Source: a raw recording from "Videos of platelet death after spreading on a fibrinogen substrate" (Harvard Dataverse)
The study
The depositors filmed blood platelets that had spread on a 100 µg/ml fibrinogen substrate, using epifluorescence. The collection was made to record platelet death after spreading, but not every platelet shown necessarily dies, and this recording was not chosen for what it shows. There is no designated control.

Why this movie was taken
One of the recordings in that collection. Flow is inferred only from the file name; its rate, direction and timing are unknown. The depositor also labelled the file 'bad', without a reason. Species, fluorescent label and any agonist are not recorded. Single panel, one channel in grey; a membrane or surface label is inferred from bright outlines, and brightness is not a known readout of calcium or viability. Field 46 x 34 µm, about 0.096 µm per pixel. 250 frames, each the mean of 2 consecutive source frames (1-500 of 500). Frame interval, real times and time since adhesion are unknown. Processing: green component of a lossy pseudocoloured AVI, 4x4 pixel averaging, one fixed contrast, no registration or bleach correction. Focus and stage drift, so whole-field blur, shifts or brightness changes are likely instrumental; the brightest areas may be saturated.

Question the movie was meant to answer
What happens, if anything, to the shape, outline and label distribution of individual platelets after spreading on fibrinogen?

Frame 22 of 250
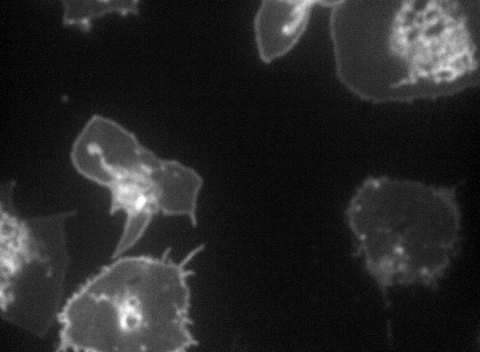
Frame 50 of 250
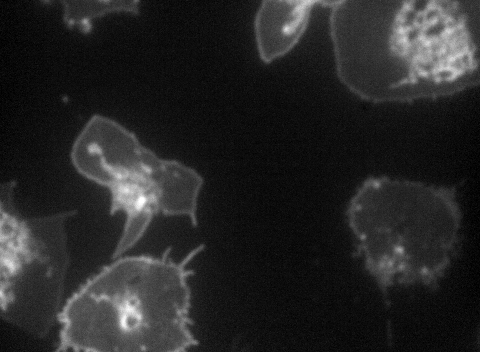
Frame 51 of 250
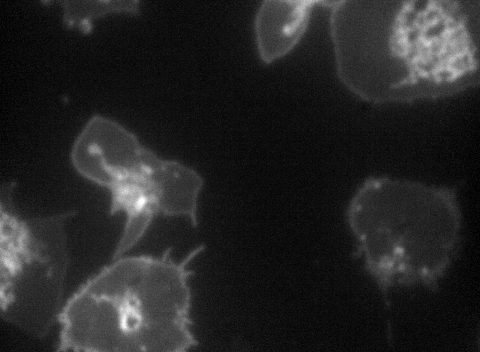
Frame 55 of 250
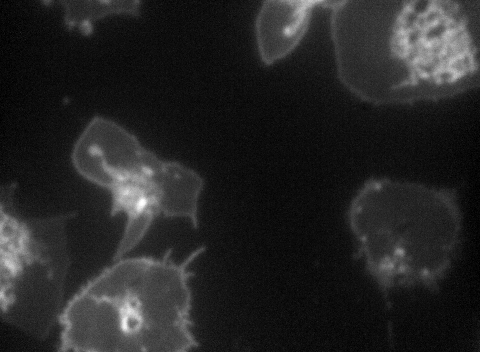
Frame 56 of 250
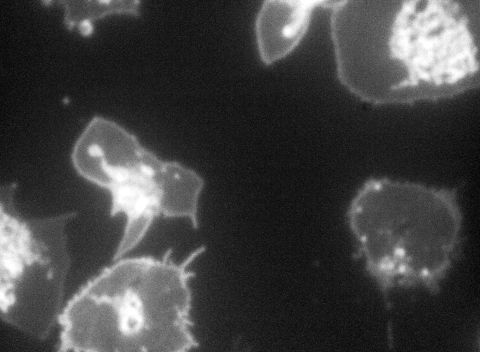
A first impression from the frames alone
Label gathers abruptly, then progressively, at one pole while the outer edge holds. The frames show a hazy patch at frames 11-12 that condenses into spots. The spots keep brightening and partly merge to frame 250, while the lower and three-lobed cells fade. Established: activated platelets normally gather granules and internal membrane at the centre, so gathering at the margin is atypical. Inference: membrane folds pulled in by asymmetric contraction, a cap of label-bearing surface molecules moved toward one pole, local vesiculation, or capture of a drifting membrane fragment that then fuses or fragments. An abrupt start suits capture or a local release of tension; slow later gain suits continuing transport.

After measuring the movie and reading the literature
Passing debris coincides with new platelet edge patch
In one platelet, a bright patch appears near one edge within two frames, at the same moment that out-of-focus material sweeps across another part of the view, and it then keeps brightening; whether the patch came from that material or from the cell itself is not shown.

The tests that would settle the cause could not be run: there is no flow log, second label or depth, and the tool calls are used up. What follows is one onset in one platelet.

SEEN. A spread platelet about 11 um across, with a fibre trailing downward, gains a bright patch beside the fibre's base. Over frames 11-12 the patch rises by half (44 to 67 grey levels, SD before 1.5) while the sheet is flat. Haze resolves into spots, and the patch-to-interior ratio climbs from 2.1 to 3.3. Existing spots in the same cell stay flat or fall. The late climb correlates with focus, so it is less secure than the onset. The edge holds only broadly: area falls about 6%, and the right rim remodels from f12-13.

Frame 11 also holds the largest background transient of the movie, a defocused streak at upper left. A hovering body disappears, a blob on another platelet doubles and a bead shifts down. The coincidence was found after seeing the patch. The second-largest transient, frame 129, brought no patch step.

INFERRED. I favour arrival of material from the fluid, at about 0.5. The patch gained light and the rest of the cell ended near its level just before onset. But this budget is weak: a spread loss equal to the gain would be only about two standard deviations, the rest of the cell does decline by about 8k after f12-13, and nothing is seen arriving at this cell. A mechanical jerk on loose membrane (0.2) and an internal event (0.2) remain open. The later gain has no shown cause.

RAW DATA. Each frame averages two source frames, so a one-frame jump can look like a two-frame rise and a moving object like a streak. Averaging cannot create a lasting patch. Widefield imaging cannot say whether the patch lies in, on or above the platelet. The green part of a pseudocoloured lossy file may be non-linear, which affects amounts and the light budget, not the presence of the patch.

REPEATS. None of four other movies, from two source files, shows such an onset. Two contain off-centre clusters that look brighter with time, unmeasured; marginal accumulation may not be unusual here.

SOURCE AND LITERATURE. The record has no paper and does not mention the patch. The nearest paper opened, PMC5459805, concerns ballooning and vesicle shedding, mainly on collagen. Debris settling on an adherent platelet is ordinary, so interest is low. Unaveraged linear frames, a flow log and a second label would decide it.

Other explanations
1. A fluid or mechanical jerk folded or retracted loose membrane at the downstream pole (about 0.2). For: same-time rim change, bead moves down, fibre trails down. Against: no clear compensating loss, though that test is weak.
2. Internal event: secretion, opening of internal membrane to label, or local vesiculation (about 0.2). For: gain without clear loss, hazy start, condensation, continued rise, no arriving object seen. Against: coincidence with the largest transient.
3. Gathering of the cell's own label by contraction or capping (about 0.07 for the onset; open for the slow gain). For: rest of cell falls slightly after f12. Against: two-frame onset, flat sheet.
4. Focus, lamp or compression artefact (<0.03 for the onset). Against: sheet and existing spots nearly flat at f11. Focus can contribute to the late slope and the f205-220 step.

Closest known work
Nearest opened: PMC5459805 (passages): adherent platelets balloon and their spread procoagulant membrane breaks into microvesicles. Same: live membrane remodelling and free vesicles. Differs: mainly collagen, shedding rather than a patch gained at one edge. PMC6012506 (opened, passages): procoagulant spreading and break-up by coalescence. Same: merging membrane. Differs: collagen, shedding. PMC13365112 (opened, passages): platelet-derived microparticles and adhesion under flow. Same: vesicles, platelets and flow. Differs: aggregate-level measures at 10x. Gaertner 2017 (platelets as mechano-scavengers) was met only as a citation in PMC10754843, not opened: a lead from memory. Left as new: only this single patch and its same-frame coincidence; no new process is shown.

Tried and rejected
Focus, exposure step and bleaching as the cause of the onset: rejected. Trailing fibre as the source: its brightness is flat, about 6.2 before and after. Arrival directly over the patch: looked for, not found. Second patch step at f210-212 beside a small flash at f210 (5.6): nothing seen arriving and focus shifting, so not relied on. Continued label uptake argued from sheet 23 to 29: withdrawn, because that rise is the f56 brightness step; after it the sheet is flat (29.0 to 29.4) while the lower and three-lobed cells fade.

